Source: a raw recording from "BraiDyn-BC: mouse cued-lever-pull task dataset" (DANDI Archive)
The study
25 water-restricted, head-fixed mice learned over 15 sessions to pull a lever with the right forelimb within 1 s of a tone and hold it for water, during wide-field cortical imaging. The same mice were also imaged at rest and, after training, anaesthetised with sensory stimuli.

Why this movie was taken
It is one of many routine recordings in a collection linking cortex-wide activity to behaviour; nobody chose it for what it shows. Awake male VGluT1-Cre::Ai162 mouse, 127 days old, training day 13. GCaMP6s in excitatory neurons reports population calcium through intact skull, not single cells. Olfactory bulbs top, visual cortex bottom, left hemisphere left. Left panel: blue-excited fluorescence, fixed contrast. Right panel: blue minus violet dF/F against each pixel's 25th percentile in this clip, -6.3% (black) to +30.4% (white); some vessel signal may remain. 199 frames, 9 raw frames averaged each (about 0.3 s), 0 to 59.4 s; no scale. Tones: 3.9, 28.1, 33.3 s (pull too short); 10.6, 17.3, 57.5 s (missed); 49.7 s (success, water 50.6 s). Many other pulls, mainly 20.8-23.8 and 36.3-44.7 s; licks 4.3-4.7, 50.1-51.2 s. Load-sensor movement is highest around 4-6, 22-24, 38-46 and 50-54 s.

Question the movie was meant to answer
Does activity across dorsal cortex change around tones, pulls, licking, water or body movement, and if so where and when?

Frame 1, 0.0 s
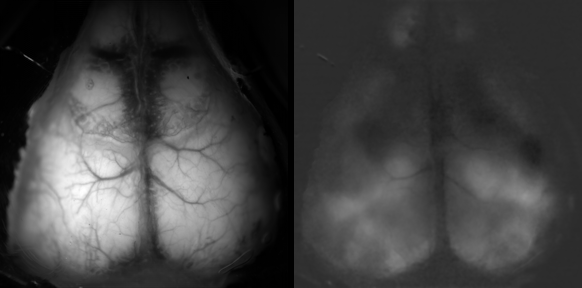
The dorsal cortex of an awake, head-fixed mouse is seen through the intact skull: olfactory bulbs in front, then frontal and motor cortex, somatosensory cortex, and retrosplenial and visual cortex behind. Excitatory neurons carry GCaMP6s, which brightens as calcium enters during firing and decays over hundreds of milliseconds, so each patch sums many cell bodies and their processes, weighted toward upper layers. Dark branching vessels and the midline sinus absorb light over this tissue.

In other work, a learned pull engages motor and forelimb somatosensory cortex, while movement and arousal recruit much wider areas. This session tests which of these accompany tones, mostly unsuccessful pulls, licking and reward.

Before the first tone, the cortex is already active, mainly toward the back. Calcium stands moderately above each pixel's low reference in visual and posterior parietal territory on both sides, in a strong band across the right posterior somatosensory-parietal region, and in a rounded patch beside the left midline, probably hindlimb or trunk somatosensory cortex. Frontal-motor cortex sits near its reference, and the olfactory bulbs, especially the left, are modestly raised, perhaps with sniffing. This probably reflects spontaneous activity or small movements; one frame cannot separate these, and residual haemodynamic signal may contribute.

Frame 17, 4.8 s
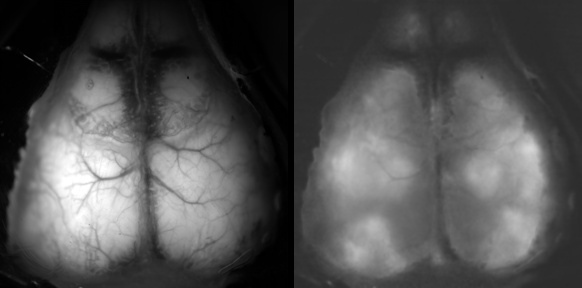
The excitatory network moves from shifting regional activity before the tone to near cortex-wide activation as the mouse pulls and moves. The posterior activity fades within about 1 s. By 1.5 s frontal-motor cortex and a lateral sensory strip have risen on both sides, while both visual areas dip far below their references. That symmetry suggests shared drive through callosal or thalamocortical pathways. Visual cortex recovers between 2.4 and 3.0 s, first on the right. All this happens with little body movement, and the frontal rise precedes the 3.9 s tone, so the tone did not start it; spontaneous activity or preparation could have.

The broad rise begins around 4.2 s, as the too-short pull starts at 4.1 s. By 4.8 s calcium is high across lateral somatosensory cortex, visual cortex and paired rounded medial patches, whose symmetry supports the hindlimb/trunk assignment. Frontal-motor cortex, already active, gains almost nothing. Such breadth, during strong body movement and licking, probably reflects sensory feedback plus arousal, though tone, pull and licking overlap too closely to separate. The midline sinus brightens in the same step as the pull, so blood or motion signal may contribute.

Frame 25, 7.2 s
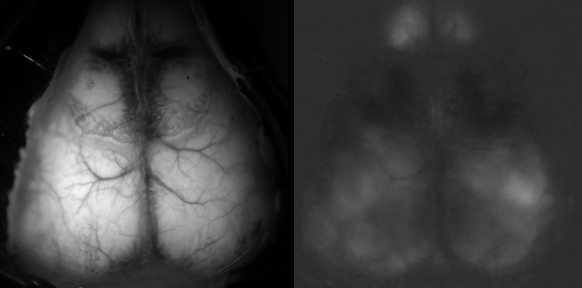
The excitatory cortex comes down from its broad activation as body movement falls to about the session average after 6 s, and it does so from front to back. Frontal-motor calcium collapses between 5.1 and 5.7 s and is slightly below its low reference on both sides by 6.3-6.9 s, probably from reduced firing, though the delayed blood response to the preceding activity could deepen the dip. Somatosensory and visual cortex decline more slowly. A brief pull at 6.3 s falls in this period, so continuing limb, whisker or postural feedback probably kept posterior neurons firing longer than GCaMP6s decay alone would show. The paired medial patches lose their distinct outlines, while a right posterolateral focus, probably posterior barrel or adjoining cortex, stands out from 6.0 s, peaks near the 6.3 s pull and remains strongest at 7.2 s.

The olfactory bulbs lag behind: both rise through the movement, the left more, peak at 6.0-6.6 s and are still high at 7.2 s while cortex dims. That lag argues against a purely shared optical change and suggests odour- or sniff-driven input to mitral and tufted cells, although breathing was not measured here.

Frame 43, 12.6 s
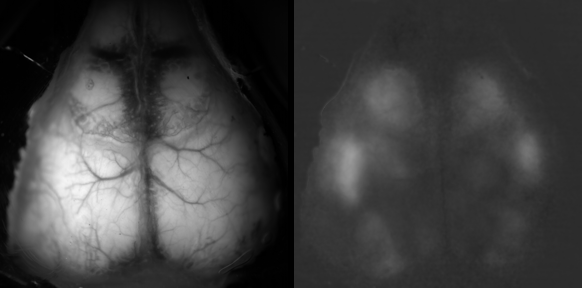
The excitatory cortex falls quiet, then re-engages a paired frontal-lateral sensory network. By 8.1 s olfactory bulb calcium is back near reference, and lateral sensory cortex sinks well below it on both sides, deepest at 8.7-9.0 s. Its recovery by 9.9 s favours a pause in firing over slow blood change alone, though the latter may deepen the dip.

Small frontal patches, probably secondary motor cortex, reappear by 9.0 s, and lateral sensory cortex, chiefly the left, joins by 9.9 s, both before the missed 10.6 s tone. Just after the tone, at 10.8-11.1 s, lateral sensory calcium drops back to reference and visual cortex dips well below it, more on the left. Frontal cortex then rises sharply at 11.4 s with lateral cortex following, about 0.8 s after the tone. So the ongoing pattern was interrupted and then resumed more strongly; one trial cannot show whether the tone did either. Visual cortex recovers by 12.6 s, when lateral sensory calcium, strongest on the left, outlasts the frontal peak.

The frontal rise with a visual dip repeats the 1.5 s motif, suggesting a recurring network state. With no pull or lick logged, facial movement or whisking could drive it, but neither was measured here.

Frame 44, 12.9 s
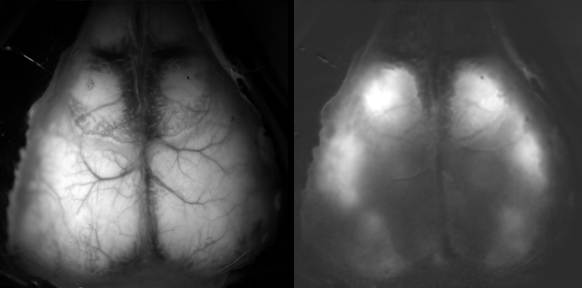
The excitatory network fires a second, much stronger frontal burst as the mouse pulls the lever at 12.9 s, about 2.3 s after the missed tone and too late to count. Within one 0.3 s step, calcium in frontal-motor cortex jumps by roughly 17-21% on both sides, reaching the display ceiling in the left anterolateral part. That is fast enough to need near-synchronous firing of many neurons, since GCaMP6s itself rises over a substantial part of this interval. Lateral sensory cortex, already active, brightens and spreads forward toward the frontal patches. Visual cortex gains modestly, and medial parietal-retrosplenial cortex changes least.

The delay makes a direct tone response unlikely, while the pull makes motor output plus forelimb and facial feedback the simplest reading. The burst is nearly symmetric, though, and centred anterolaterally, near tongue-jaw motor cortex in other work (PMC8285666), so it is not a pure right-forelimb command; an accompanying facial action is a guess, and no lick is logged. Thin paired light-dark edges along vessels and a brighter sinus suggest a slight brain shift or blood signal with the pull, which cannot readily produce such broad regional gains.

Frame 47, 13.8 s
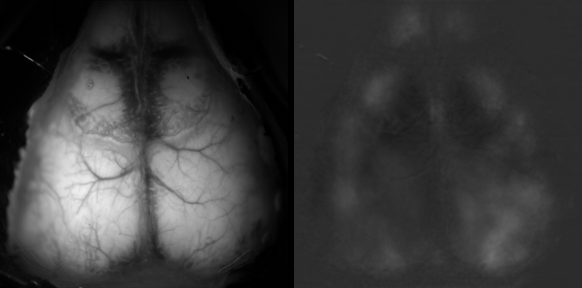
The burst ends almost as abruptly as it began, and excitatory activity again withdraws from front to back, as after 4.8 s. Frontal-motor and lateral sensory calcium falls steeply by 13.2 s and is mostly gone by 13.8 s. Given GCaMP6s's slow decay, the neurons probably stopped firing together soon after 12.9 s, as the brief pull ended. Medial frontal and adjoining motor cortex then drops slightly below reference on both sides, while small anterolateral patches stay raised. Recurrent inhibition could produce this pause, but the delayed blood response to so strong a burst could also darken it; the faint brightening along the frontal midline vessel shows that some blood signal may remain.

Both olfactory bulbs rise by 13.2 s, the left more, peak by 13.5 s and begin to fall by 13.8 s. As after 4.8 s, they lag a pull, which fits sniffing or other movement-linked input. Right visual and posterolateral cortex retains calcium longer than the left, so the hemispheres separate once the shared burst ends. The 12.9 s pull and its movement may have left some left-body or whisker feedback, but nothing recorded explains why the right side holds on.

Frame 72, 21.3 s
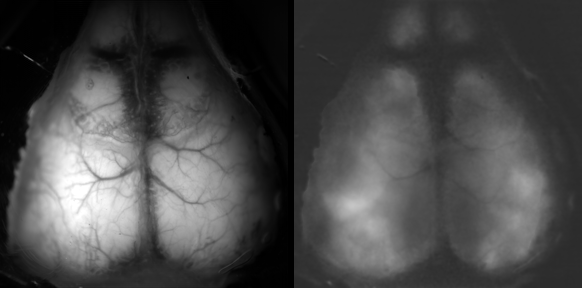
The excitatory cortex fires repeated bilateral frontal bursts, then becomes engaged almost everywhere as the mouse starts pulling. Anterolateral frontal cortex rises at 14.4-15.0 s while lateral sensory and left visual cortex sit below reference, peaks at 15.3 s, then falls below reference by 16.5 s. This needed no tone, pull or lick.

Around the missed 17.3 s tone visual cortex, mainly left, is already raised. Anterolateral frontal cortex begins to rise on both sides by 17.7 s and jumps at 18.3 s to about 29% on the left and 22% on the right, almost as strong as at 12.9 s, with smaller visual foci; it is gone by 19.2 s. The peak comes about 1 s after the tone, so a delayed response is possible, but the untriggered 15.3 s burst shows coincidence is too. Orofacial action is a guess; no lick is logged.

From 19.5 to 20.4 s a compact right lateral focus, probably barrel cortex, is active while visual and frontal areas dip, perhaps from left whisker input.

At the first pull, 20.8 s, frontal and lateral cortex rise together, then activity spreads back. By 21.3 s both hemispheres and the olfactory bulbs are raised, most in left posterolateral sensory and visual cortex, favouring arousal plus feedback over a right-forelimb command alone.

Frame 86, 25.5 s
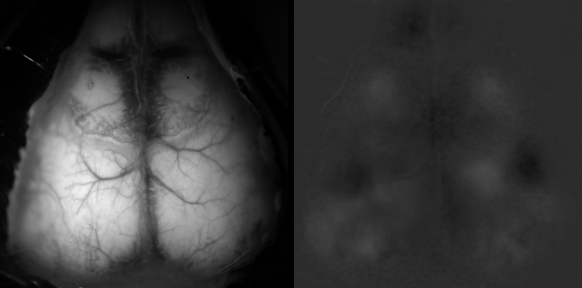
The cortex sustains a sensory-dominated state through the pulling bout, then drops out of it within about a second of the last pull at 23.8 s. By 21.9 s somatosensory and visual calcium has surged on both sides, reaching the display ceiling in left posterolateral cortex, probably barrel or adjoining cortex. This lies too far back for forelimb cortex, so whisking and body feedback plus arousal fit better than the pull command alone.

Anterolateral frontal cortex does the opposite, falling by 21.9 s and staying below reference on both sides from 22.8 to 24.0 s. Its patches reappear by 24.9 s as sensory cortex collapses; so quick a reversal favours a real firing change, perhaps inhibition, though blood signal may deepen the dip.

The olfactory bulbs stay high until 24.0 s, then fall with sensory cortex, unlike earlier, when they outlasted it. By 25.5 s paired lateral foci are below reference near the former peaks, suggesting a firing pause or delayed blood response, while a right medial patch, probably hindlimb/trunk, remains weakly active.

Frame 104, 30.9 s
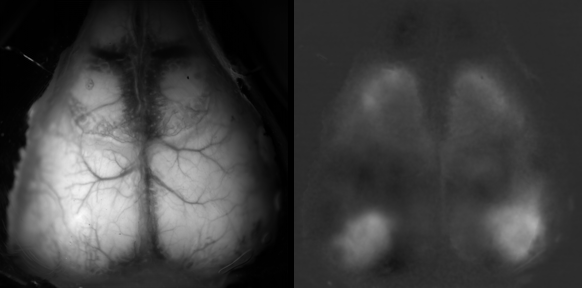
The excitatory cortex passes through three successive bilateral patterns around this tone, and the first begins before it. By 26.4 s left lateral sensory cortex and both medial frontal areas are active, while right visual-parietal cortex drops below reference. The right lateral focus joins by 27.0-27.3 s, and the left nears the display ceiling by 27.9 s. The left focus lies where a right-side stimulus, logged as whisker, excited this mouse's cortex under anaesthesia, so barrel cortex is likely. The 28.1 s tone therefore meets an already engaged sensory-frontal network, perhaps reflecting whisking.

That network fades through 29.1 s, around the too-short pull at 28.4 s, with no distinct forelimb-cortex peak in these samples, although a brief one could be missed. At 29.4 s, about 1 s after the pull, anterolateral frontal cortex jumps from 2% to 14-18% on both sides, with the lateral strip; crescents persist until 30.0 s as medial sensory-parietal cortex dips, deepest on the left. Outcome or facial action could drive this, as a guess.

Visual cortex dips at 30.3-30.6 s, then paired visual foci rise steeply by 30.9 s, the right larger. Raw fluorescence also brightens at the left focus, supporting a real calcium rise. With no visual stimulus logged, rebound or eye-movement-related firing is possible; the delay argues against a direct tone response.

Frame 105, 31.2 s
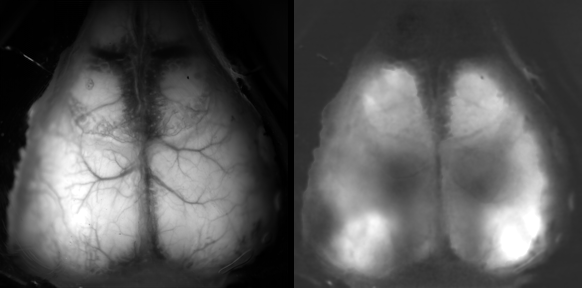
The excitatory network ignites across most of dorsal cortex within one 0.3 s step, building on the frontal and visual activity already present at 30.9 s. Calcium jumps throughout frontal-motor cortex on both sides, the visual foci strengthen until the right reaches the display ceiling, and lateral sensory cortex joins, more strongly on the right. As at 12.9 s, such speed needs near-synchronous firing, but this burst has a far stronger visual component.

Medial sensory cortex, probably hindlimb/trunk, recovers only to about its reference or slightly above, and retrosplenial cortex gains modestly, so recruitment remains selective. The sinus stays darker than the tissue and the olfactory bulbs remain low, arguing against a uniform optical or blood-related brightening.

The burst comes about 3 s after the last tone and 2 s before the next, so neither is a likely direct trigger. An arousal shift with whisking or eye movement could recruit this network, but that is a guess; a spontaneous cortical event is also possible.

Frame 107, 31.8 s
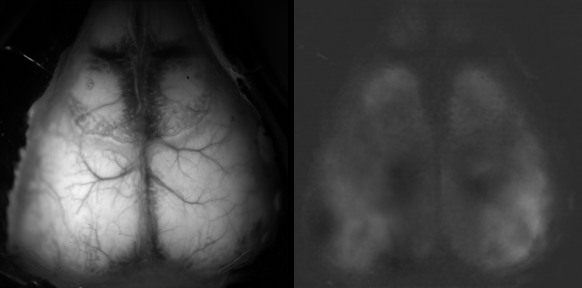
The excitatory network shuts down its burst within about 0.6 s, and nearly everywhere together, not from front to back as after 4.8 and 12.9 s. By 31.5 s visual foci and anterolateral frontal cortex have each lost about a third of their peak, lateral sensory cortex about a quarter, and retrosplenial and medial somatosensory cortex very little. By 31.8 s nearly all areas have collapsed. Such parallel decay suggests that synchronous firing largely stopped around 31.2-31.5 s across the network, perhaps through recurrent inhibition or loss of a shared thalamic or arousal drive. The final fall is quick for GCaMP6s and the sinus dims too, so scattered light, blood or motion signal may steepen it.

Weak calcium remains in anterolateral frontal, left visual and especially right visual and posterolateral cortex, as at 13.8 s. Parts of medial somatosensory cortex sit near or slightly below reference. The olfactory bulbs rise only from about 1% below to 1% above reference, so any pairing with the dimming cortex is slight here, and no pull is logged. The burst is over before the 33.3 s tone.

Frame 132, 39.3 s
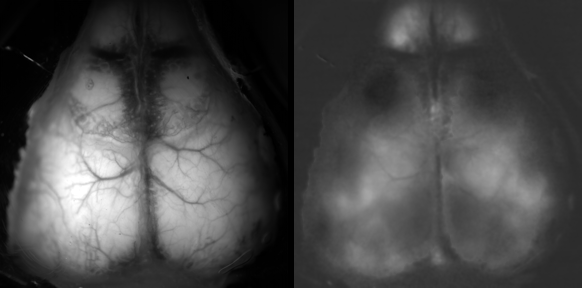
The excitatory cortex rebounds from its burst into a deep pause. From 32.4 to 33.0 s, before the tone, visual, lateral sensory and frontal-motor cortex lie below reference, visual cortex at the display floor. The pause overlaps many burst sites, so delayed blood response may deepen it, but recovery by 34.2 s suggests returning firing too.

After the 33.3 s tone and the too-short pull at 33.6 s, paired limb/trunk and posterolateral sensory areas and the olfactory bulbs are active. At 35.1-35.4 s activity switches to anterolateral frontal crescents, stronger on the left. Similar crescents peaked 1.3 s after the 28.1 s tone, about 1 s after its failed pull, against 1.5 s here, perhaps reflecting outcome or facial movement; yet the bursts at 15.3 and 18.3 s had no pull. By 36.0 s most of cortex, including frontal, medial somatosensory and forelimb areas, dips below reference.

Brief pulls at 36.3 and 37.6 s, with little body movement, bring only slight, mainly right posterolateral and medial gains, and cortex is quiet between them. Sensory calcium builds by 38.1 s and strengthens by 39.3 s with strong body movement and longer pulls, while anterolateral frontal cortex stays low. This favours body feedback and arousal over brief pulling itself, although midline vessel edges indicate some motion or blood signal.

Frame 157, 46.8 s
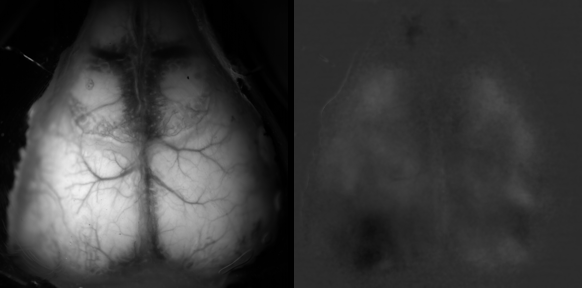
The excitatory cortex holds a sensory-dominated state through the long pulling bout, then leaves it as pulling and strong movement stop. The state recurs without a tone, so movement and arousal explain it better than the cue. Its focus shifts within the bout: calcium is strongest in right somatosensory cortex at 40.5 s and in left posterolateral cortex, probably posterior barrel or adjoining cortex, at 41.7-42.6 s, which suggests changing whisker or body feedback. Anterolateral frontal cortex stays low except from about 42.3 to 43.2 s, when it joins a broader activation that peaks near 42.9 s, before returning to reference by 43.8-44.4 s.

Somatosensory cortex and the olfactory bulbs fade together over 45.3-46.5 s, about 1 s after the last pull at 44.7 s, as after the earlier bout. By 46.8 s weak frontal patches return, repeating that exchange. Left visual cortex now drops a few per cent below reference while the right does not. The dip misses the strongest earlier activity, so a local firing pause fits better than delayed blood response alone, though its cause is unknown.

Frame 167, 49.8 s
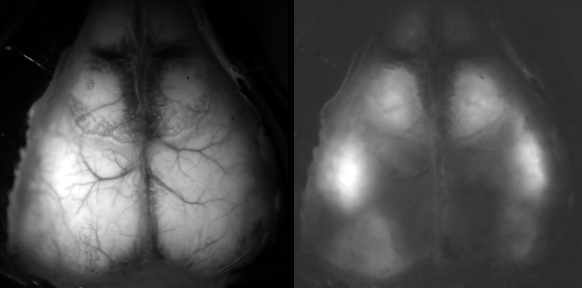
The excitatory cortex enters the successful trial with its frontal-lateral sensory network already engaged. That network, probably motor plus barrel cortex, rises on both sides by 47.4-47.7 s, weakens at 48.3 s, then returns much more strongly by 48.9 s, still before the 49.7 s tone. The left lateral focus, which matches the site excited by a right-side stimulus, logged as whisker, in this mouse under anaesthesia, grows again by 49.2 s and reaches the display ceiling at 49.8 s; its raw fluorescence also brightens, supporting a real calcium rise. Whisking or anticipation could drive this build-up, but an equally strong left lateral and frontal pattern before the 28.1 s tone, followed by a failed pull, shows that it does not guarantee success.

Left visual cortex recovers by 47.7 s, consistent with a brief firing pause. Small paired posterior visual foci persist through the 48.3 s lull, so visual activity partly follows its own course.

By 49.8 s the frontal, right lateral and left visual gains may include a tone response or pull preparation, but not water, which comes later. Frontal activity is nearly symmetric, so no distinct right-forelimb command stands out.

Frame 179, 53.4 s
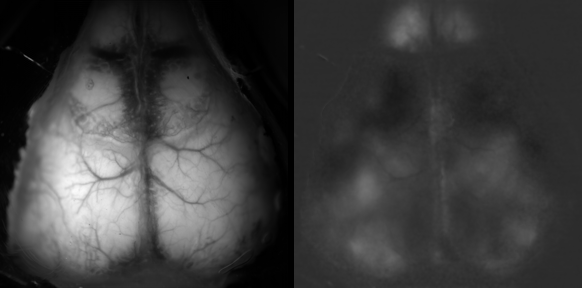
The excitatory cortex turns its focused pre-tone network into broad activation during licking and the successful pull. As licking starts, at 50.1 s, medial somatosensory cortex and the olfactory bulbs begin to rise, and by 50.4 s they are clearly up while the lateral sensory peaks fall. The spread starts before water at 50.6 s, so licking, pull onset, movement or arousal must have begun it; reward could only have helped sustain it.

By 51.0-51.6 s frontal calcium is falling and a left anterior somatosensory patch stands out, probably forelimb cortex and its hindlimb border. It lies opposite the lever arm, is stronger than its right counterpart, and grows during a second pull at 51.1-51.5 s, so right-forelimb feedback is plausible, though lever release or other movement would fit too.

Frontal cortex is at or below reference by 52.8 s, joined at 53.4 s by the former left lateral focus. Patchy posterolateral and visual activity and high bulb signal persist, consistent with ongoing movement and perhaps sniffing. A firing pause or delayed blood response could explain the dips; the sinus brightening from 50.1 to 51.6 s shows some blood or motion signal remains.

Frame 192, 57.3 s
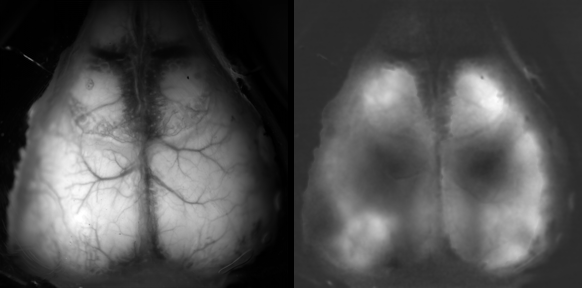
The excitatory cortex leaves its post-reward sensory state, fires a strong frontal burst, passes through a widespread pause and then ignites again. As somatosensory calcium fades, anterolateral frontal crescents emerge on both sides by 54.0-54.6 s, repeating the exchange seen after earlier bouts. They jump at 55.5 s to about 20% on the left and 16% on the right, with no tone, pull or lick, and are mostly gone by 56.4 s. Paired visual foci join at 54.6 s but drop below reference by 55.2 s and reach the display floor during the frontal burst, as at 1.5 s. That dip outstrips the modest preceding activity, so delayed blood response alone is an unlikely cause. The olfactory bulbs fade by 56.1 s, and lateral sensorimotor cortex dips by 56.4-56.7 s.

By 57.0 s visual and retrosplenial cortex have risen steeply and frontal cortex more weakly; by 57.3 s frontal, visual and right lateral sensory cortex surge together while medial somatosensory cortex is largely spared, much as at 31.2 s. The surge starts before the 57.5 s tone, so the tone did not cause it. Rebound from shared silence fits, since a shallower visual dip also preceded the 31.2 s burst; an arousal shift is another guess.

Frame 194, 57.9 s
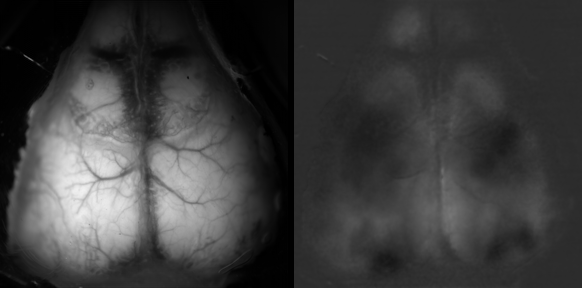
The excitatory network ends its burst within about 0.6 s, and the missed 57.5 s tone falls into that collapse. Frontal, visual and right lateral sensory calcium drops by roughly half by 57.6 s and is nearly gone by 57.9 s, so synchronous firing probably stopped soon after 57.3 s. The tone evokes no obvious added rise. It could have hastened the shutdown, but the similar collapse at 31.8 s had no tone. Auditory cortex lies at the lateral margin, so a local response could be missed.

Posterior visual cortex falls below reference, first on the left and then on the right, while retrosplenial cortex and faint frontal crescents stay slightly raised. Dips this early favour a firing pause over a delayed blood response alone. The medial somatosensory dip persists and extends anterolaterally on the right, toward forelimb cortex; no pull-related activation is evident.

The olfactory bulbs, chiefly the left, rise as cortex dims, repeating the earlier pairing, perhaps through sniffing.

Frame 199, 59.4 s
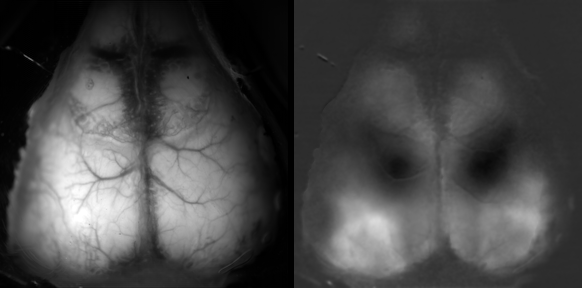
The excitatory cortex sinks into a shared pause, then ignites again from behind. The frontal crescents vanish by 58.2 s and retrosplenial calcium fades. By 58.8 s somatosensory cortex and paired visual foci lie far below reference, more widely on the right. Delayed blood response to the 57.3 s burst may deepen this, but medial somatosensory cortex was largely spared by that burst, so reduced firing probably contributes.

Left visual and retrosplenial cortex begin recovering by 59.1 s, while right visual and somatosensory cortex are still depressed. By 59.4 s calcium jumps in visual and posterolateral cortex, most on the left, where raw fluorescence also brightens. Retrosplenial cortex rises almost as much as right visual cortex, and frontal cortex less, more medially than anterolaterally. Medial somatosensory cortex stays below reference, and the olfactory bulbs, fading since 58.2 s, do not join.

A second burst after silence, about 2 s after the first, strengthens the rebound idea. In other work, quiet waking can bring synchronized cortical states that alternate between firing and silence (PMC6476345); body movement is low here, but that state is a guess. The missed tone, 1.9 s earlier, is an unlikely direct trigger.

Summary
Excitatory neurons across dorsal cortex form regional networks, usually paired across the midline, and GCaMP6s reports their summed calcium. In this mouse the cortex moved between four main states.

- Sensory-dominated state: during strong movement and longer pulling (about 4-6, 21-24, 38-45 and 50-53 s), somatosensory and often visual cortex and olfactory bulbs were active. Anterolateral frontal cortex was often low, probably reflecting body feedback plus arousal.
- Frontal-lateral sensory network: this appeared around 1.5, 10-12, 26-29 and 47-50 s, before one rewarded and several failed trials. It culminated in a 12.9 s burst as the mouse pulled late.
- Anterolateral frontal bursts: both sides jumped together at 15.3, 18.3, 29.4, 35.1 and 55.5 s, with no pull or lick at that moment.
- Frontal-visual bursts: frontal and visual cortex fired together at 31.2 and 57.3 s, largely sparing medial somatosensory cortex; both bursts collapsed within about 0.6 s. At 59.4 s, after a pause, visual, posterolateral and retrosplenial cortex led a new rise while medial somatosensory cortex stayed below reference.

Pauses after bursts probably combine reduced firing with residual blood signal.

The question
Partly. Activity clearly changes with body movement: medial somatosensory calcium tracks the load sensor closely (correlation about 0.9 over 2 s bins), and broad sensory activation fades within about a second of the last pull in each bout. Brief pulls had varied effects: those at 12.9 and 20.8 s came with a bilateral frontal jump, while those at 36.3 and 37.6 s, with little body movement, evoked little. That favours movement or arousal over the pull itself. No consistent tone response appears: networks were already active before the 10.6, 28.1 and 49.7 s tones and the 57.3 s burst began before its tone. Frontal rises 0.4-1 s after the missed 17.3 s tone and 0.8 s after the 10.6 s tone could be responses, but similar rises came without tones. A left forelimb patch at 51.6 s may reflect the right pull. Licking and water cannot be isolated, with one reward and few licks.

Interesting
1. Frontal bursts and the frontal-sensory exchange. Anterolateral frontal cortex was low during much of the pulling bouts, returned as sensory cortex fell (24.9, 46.8, 54.0 s) and fired sharp bilateral bursts between bouts. The site lies near tongue-jaw motor cortex in other work (PMC8285666), so orofacial action is one guess, inhibition during movement another. Moderately sure of the pattern, unsure of its cause. Test: film jaw, tongue and whiskers, align many bursts and bout endings, and silence this area.

2. Visual bursts after visual silence, sparing medial somatosensory cortex. The 31.2, 57.3 and 59.4 s rises each followed a visual dip, suggesting rebound or a shared spontaneous drive that excludes body-related cortex, perhaps during quiet wakefulness. Fairly sure of the selectivity; the state is a guess. Some GCaMP6 mouse lines show brief epileptiform events over 10% in wide-field imaging (PMC5604087), so these should be excluded. Test: record local electrical activity, pupil and whisking, and look for the pattern in resting sessions.

3. Olfactory bulbs following movement. Bulb calcium, mainly the left, rose and fell with body movement (correlation about 0.8 over 2 s bins) and with medial somatosensory cortex, outlasting the frontal signal after pulls (5.7, 13.2 s). The rises after the 31.2 and 57.3 s bursts were small. Sniffing during movement is a plausible cause. Moderate confidence here; the link was weaker in another mouse. Test: measure breathing, and use a calcium-insensitive fluorophore to exclude motion and optical effects.

